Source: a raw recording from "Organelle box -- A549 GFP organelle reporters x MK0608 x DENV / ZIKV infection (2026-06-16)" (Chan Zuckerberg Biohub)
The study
Live human A549 lung adenocarcinoma cells, each well carrying one GFP organelle marker and one mCherry virus reporter, are filmed with or without dengue or Zika virus, and with MK-0608 (an inhibitor of viral genome replication) or its solvent DMSO.

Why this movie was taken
It is one of 16 fields of well C6 (Zika virus plus DMSO vehicle), in a collection made to compare infection and drug arms; uninfected and MK-0608 (30 µM) wells are the comparisons. Nobody chose it for what it shows. Top left: GFP-G3BP1, a stress granule marker (maximum projection, perhaps not the full cell depth). Top right: label-free phase, one plane. Bottom left: mCherry pAL17, a Zika translocation sensor; from general knowledge, such sensors are anchored in the endoplasmic reticulum and move to the nucleus when cut by the viral protease. Bottom right: merge, GFP green, mCherry magenta. Spinning-disk confocal, 0.353 µm per pixel, gamma 0.7, bright parts may saturate. Four frames, 0, 6, 12 and 18 h after the first; filming began a few hours after virus was added, dose not given. Cells can move, divide or detach unseen between frames. Bleaching, drift and focus are uncorrected.

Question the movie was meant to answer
Do the distributions of G3BP1 and of the Zika sensor change over 18 h in virus-exposed, vehicle-treated cells, and if so when and in which cells?

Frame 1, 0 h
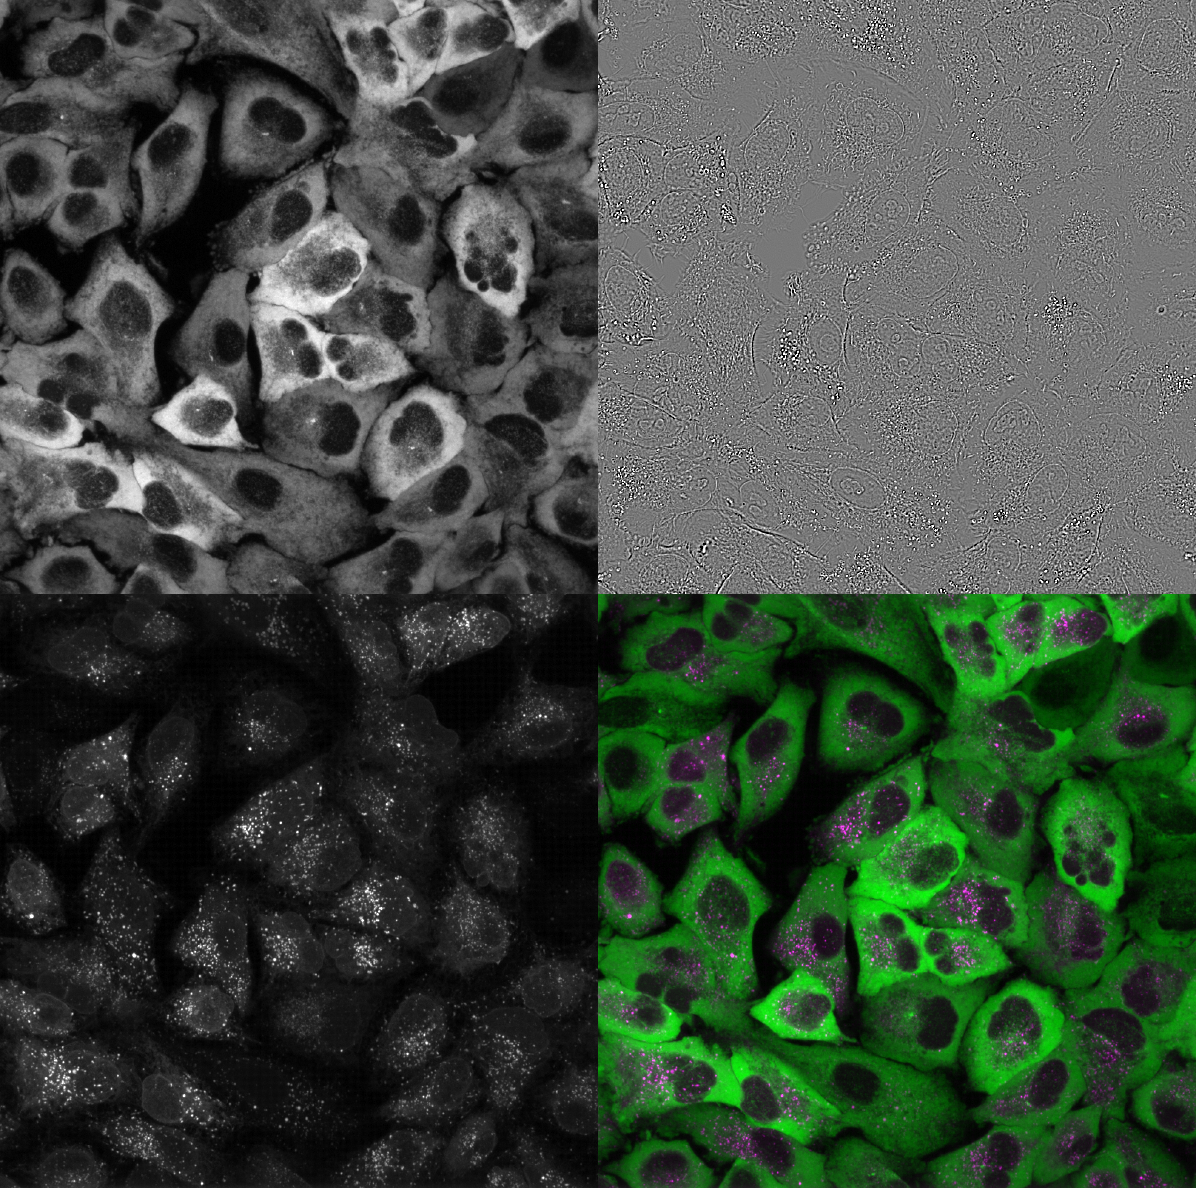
These A549 cells carry two reporters that ask different questions of a Zika infection. G3BP1 is a cytosolic RNA-binding protein which, in other work, condenses with stalled mRNAs into stress granules when translation initiation is blocked; flaviviruses often suppress that assembly, so a diffuse pattern does not rule out infection. The Zika sensor should stay tethered to the endoplasmic reticulum until viral NS2B-NS3 protease cuts it, freeing mCherry to enter the nucleus. Because protease is made from translated viral RNA, nuclear mCherry would report viral protein production inside that cell. DMSO leaves replication unblocked.

At this point, a few hours after virus was added, the cells look unstressed by this measure: G3BP1 fills the cytoplasm smoothly and is largely excluded from nuclei, with only isolated tiny specks beside some nuclei, too sparse to call a stress granule response. Its level differs severalfold between neighbours, probably reflecting reporter expression. The sensor lies in faint cytoplasmic haze and many puncta clustered near nuclei, perhaps lysosomes holding degradation-resistant mCherry; no nucleus clearly outshines its cytoplasm, so cleavage is not evident. The cells are spread and adherent in a nearly closed layer. Several have lobed or multiple nuclei, which can occur in this cancer line and need not be viral.

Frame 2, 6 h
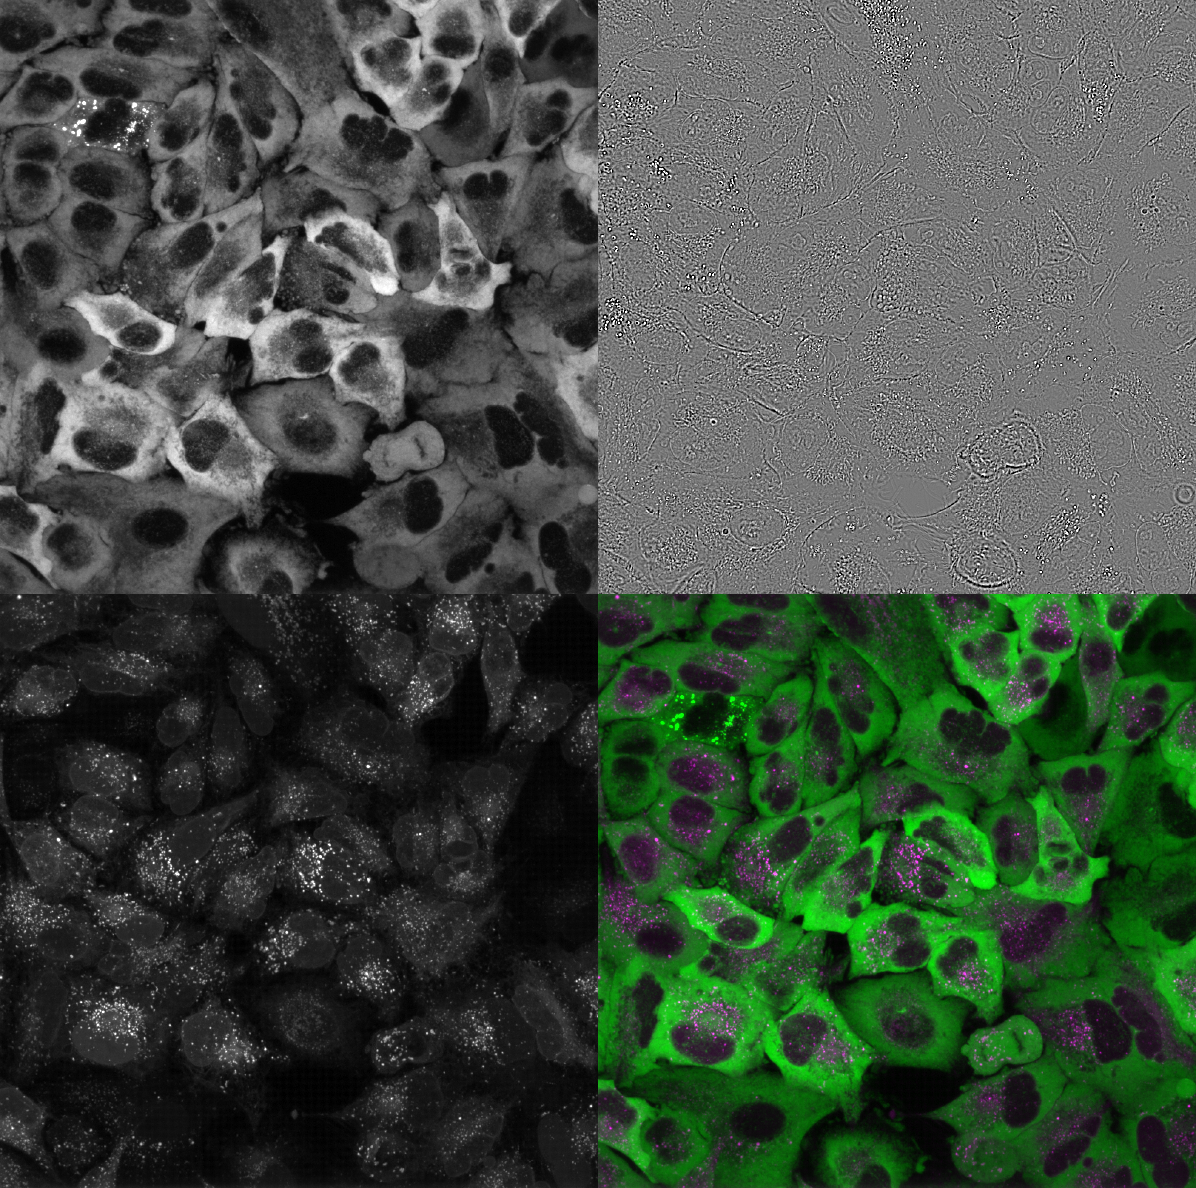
One cell has moved most of its visible G3BP1 into large cytoplasmic condensates, leaving the cytosol between them dark, while its neighbours keep the smooth pattern. This looks like stress granule assembly, in which G3BP1 crosslinks mRNAs released from stalled ribosomes. Viral double-stranded RNA activating PKR, which would phosphorylate eIF2α and block initiation, is a plausible trigger, but a stress unrelated to virus could do the same. The sensor cannot decide, because this cell carries almost no mCherry. Elsewhere, puncta still cluster beside nuclei; a few nuclei hold roughly twice the sensor of their surrounding cytoplasm, but so do some in uninfected wells, so protease activity cannot yet be called. With six hours between frames, the onset is unknown, and the cell cannot be traced back confidently.

The population otherwise looks viable: cells have spread across the main gap, although smaller openings have appeared elsewhere, so bare area falls only from about 8% to 5%. One rounded cell is in late anaphase or telophase, with two separated chromosome plates excluding G3BP1 and a waist forming between them.

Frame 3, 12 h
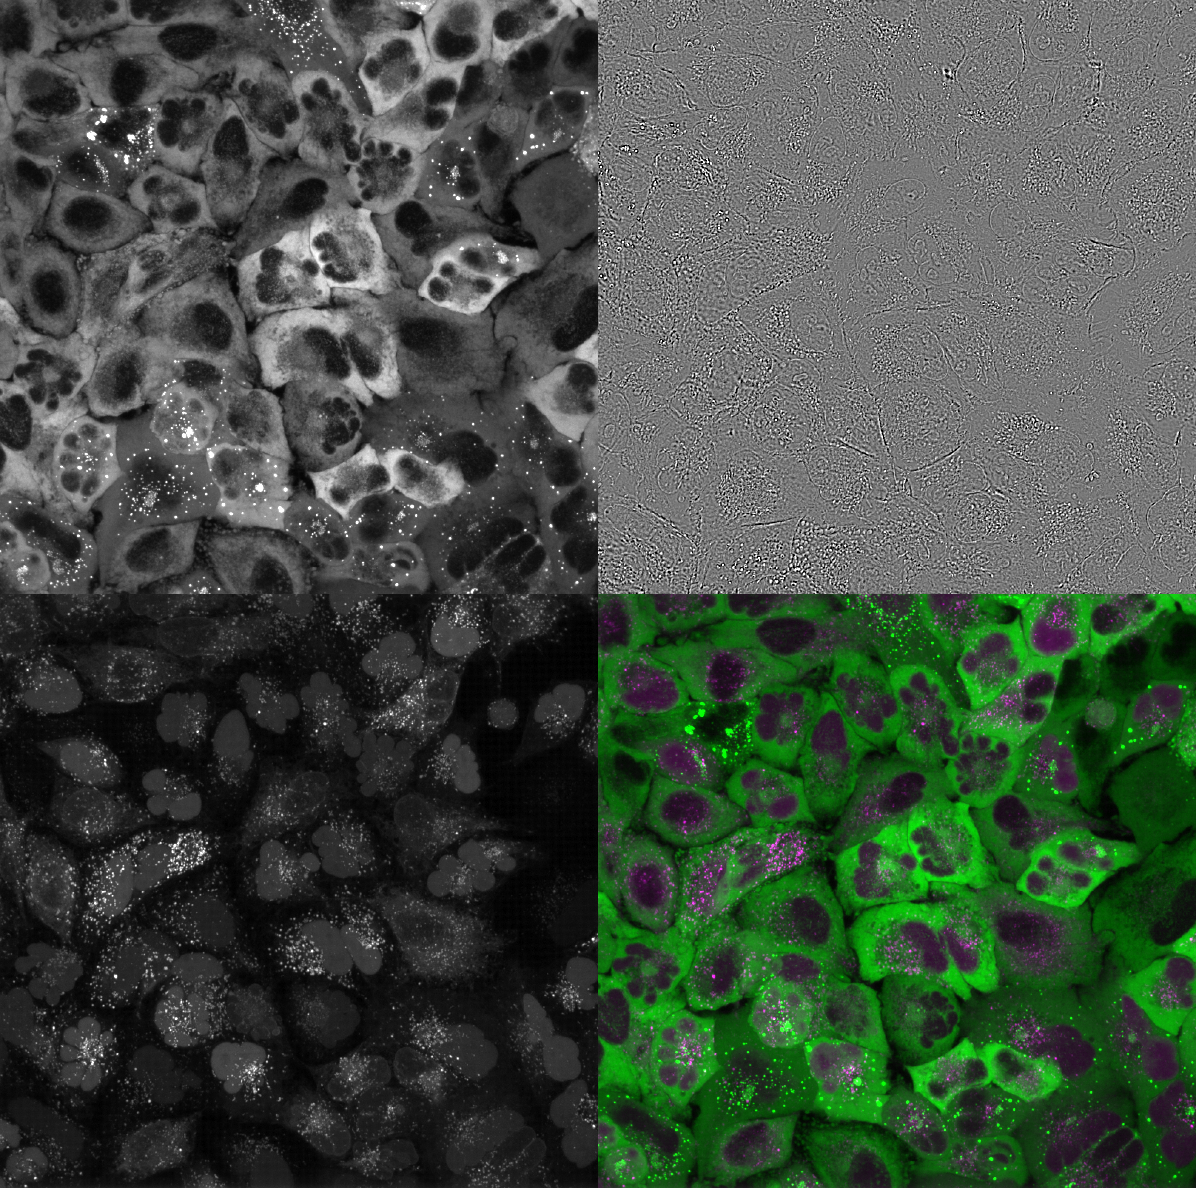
Viral protease is now evidently active in about half of the cells: the sensor fills their nuclei evenly above the cytoplasm, as expected once NS2B-NS3 cuts mCherry from its membrane anchor. Uninfected wells at this time show no such shift. For most cells that step falls between 6 and 12 h, though others still keep the sensor cytoplasmic, so infection is probably asynchronous.

Many sensor-positive nuclei are also deeply lobed, several forming rosettes around a cytoplasmic centre, more than in uninfected wells, which makes the virus a likely cause. In other A549 work, Zika factories gather at the microtubule organising centre, with a microtubule cage around factory and nucleus (PMC13288479); that could indent the nucleus.

G3BP1 has condensed in roughly twenty cells, often as a cluster by the nucleus plus scattered round granules, most under 2 µm and overlapping sensor puncta no more than chance predicts. Unlike the 6 h cell, which apparently persists with coarser condensates, these keep much G3BP1 diffuse. Most have sensor-filled nuclei, yet many other sensor-positive cells, including several rosettes, stay smooth, so protease activity does not guarantee granules. They may be stress granules, or RNase L bodies, which also hold G3BP1 but are smaller, rounder and independent of PKR (PMC10830107).

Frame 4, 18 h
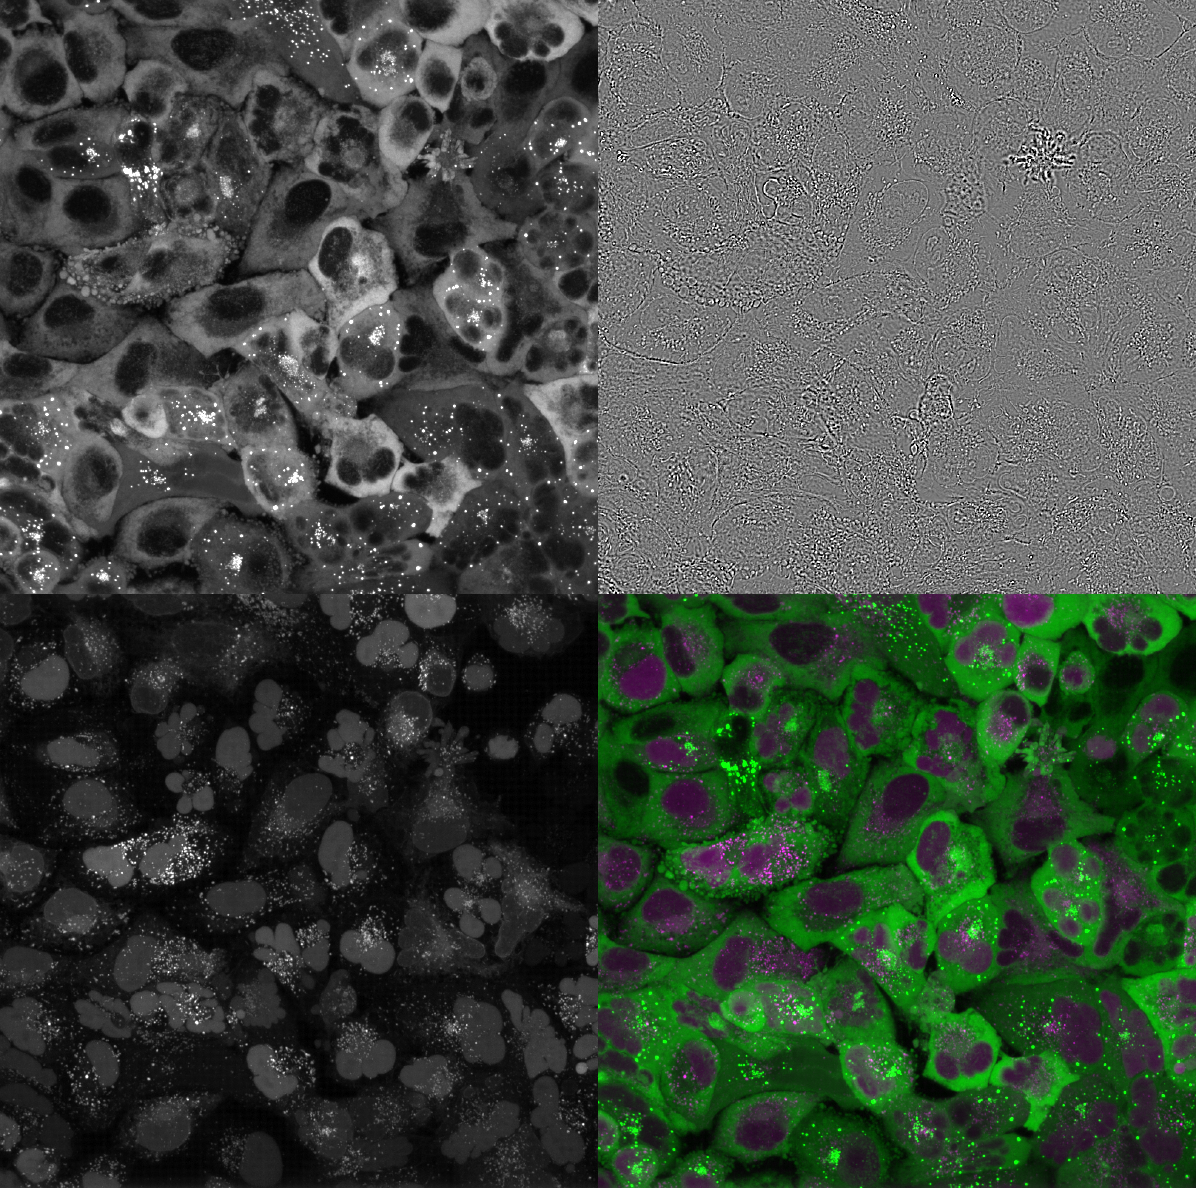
Viral protease is now reported in more of the layer, well over half of the cells, and some cells look close to death. The heavily puncta-laden, elongated cell already had two sensor-filled nuclei at 12 h; both now hold more mCherry, so released sensor has probably kept accumulating. The small blebs at its edge have become larger and more numerous, suggesting a contracting cortex, perhaps from apoptosis, although milder edge blebs also occur in uninfected wells. Elsewhere a cell has collapsed into a phase-dense body with radiating arms that still contain both reporters; viral killing is likely, though no death marker confirms it.

G3BP1 condensation reaches more cells, about thirty, commonly as a cluster beside or between nuclear lobes plus scattered granules. One lobed cell with few granules at 12 h now has many. The clusters could be stress granules or RNase L bodies gathered along microtubules. Recruitment to viral factories is disputed: G3BP1 was isolated with Zika replication complexes in one study (PMC6613768), but was not enriched at them in A549 cells in another (PMC10830107). Many sensor-positive cells, often with oval nuclei, remain smooth, so condensation still does not simply follow protease. In the MK-0608 wells, fewer nuclei are sensor-filled and far fewer granules have formed, so both responses probably depend on viral replication.

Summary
The two reporters read different sides of a Zika infection: viral protease activity, and the cell's handling of its RNA. At 0 h, G3BP1 was smoothly cytoplasmic and the sensor formed faint haze and puncta near nuclei, so neither reported a clear response. At 6 h, one cell had condensed most of its G3BP1, while another was finishing mitosis; nuclear sensor was not clearly above that in uninfected wells. By 12 h, the sensor filled about half of the nuclei, as expected when NS2B-NS3 frees mCherry from the endoplasmic reticulum. Many of those nuclei were deeply lobed, and roughly twenty cells held G3BP1 granules. By 18 h, more cells had sensor-filled nuclei and condensates, often clustered beside or between nuclear lobes; an elongated cell already sensor-filled at 12 h had gained more nuclear mCherry and larger blebs, and another cell had collapsed. Probably, replicating virus raises protease above a detectable level at different times in each cell, then some cells sense viral RNA and condense G3BP1, and a few begin dying.

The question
Largely answered for when, partly for which cells. Both distributions changed. The sensor became nuclear in about half of the cells between 6 and 12 h, with more at 18 h (compare the 6, 12 and 18 h frames). G3BP1 condensed in one cell by 6 h, about twenty by 12 h and about thirty by 18 h. The two changes overlap in most granule-bearing cells, but many sensor-positive cells kept smooth G3BP1, and the first condensed cell carried almost no sensor. Six-hour gaps and moving cells prevent firm tracing, so the order within most cells is unknown. Neither change appeared across two uninfected fields, one with DMSO and one with MK-0608. In two Zika fields with MK-0608, about a fifth of nuclei were sensor-filled at 12 h and about two fifths at 18 h, with few granules. Virus is therefore the likely cause, and the drug delays or reduces rather than abolishes the response; these are fields from single wells, not independent repeats.

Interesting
1. Lobed, rosette-like nuclei became common by 12 h and were rarer in uninfected fields. Viral factories and the microtubule cage around them (PMC13288479) may indent the nuclei, though a few existed at 0 h. Moderately sure of the increase, unsure of cause. Score nuclear shape across arms; stain NS3, double-stranded RNA, tubulin and lamin.

2. G3BP1 clusters often sit within the rosettes' cytoplasmic centre, but several rosettes had none at 12 h, and many sensor-positive cells with oval nuclei stay smooth. Condensation may mark a later infection stage. Small round granules could be RNase L bodies, the form wild-type A549 cells make in response to double-stranded RNA, instead of stress granules, which Zika can also induce (PMC10830107). Fairly sure of the location, unsure of identity. Image every 15–30 minutes; co-stain eIF4G and viral RNA, test whether cycloheximide dissolves the clusters, and compare RNase L-knockout cells.

3. The cell condensed at 6 h kept little diffuse G3BP1, and an apparently corresponding cell retained coarse condensates to 18 h. Persistent PKR-driven arrest, or unrelated stress, could explain it; in other A549 work, Zika raised PKR-dependent phospho-eIF2α without detectable translation arrest (PMC10653888). Identity across frames is only probable. Track it more often; stain phospho-eIF2α and viral antigen, and compare PKR-knockout cells.

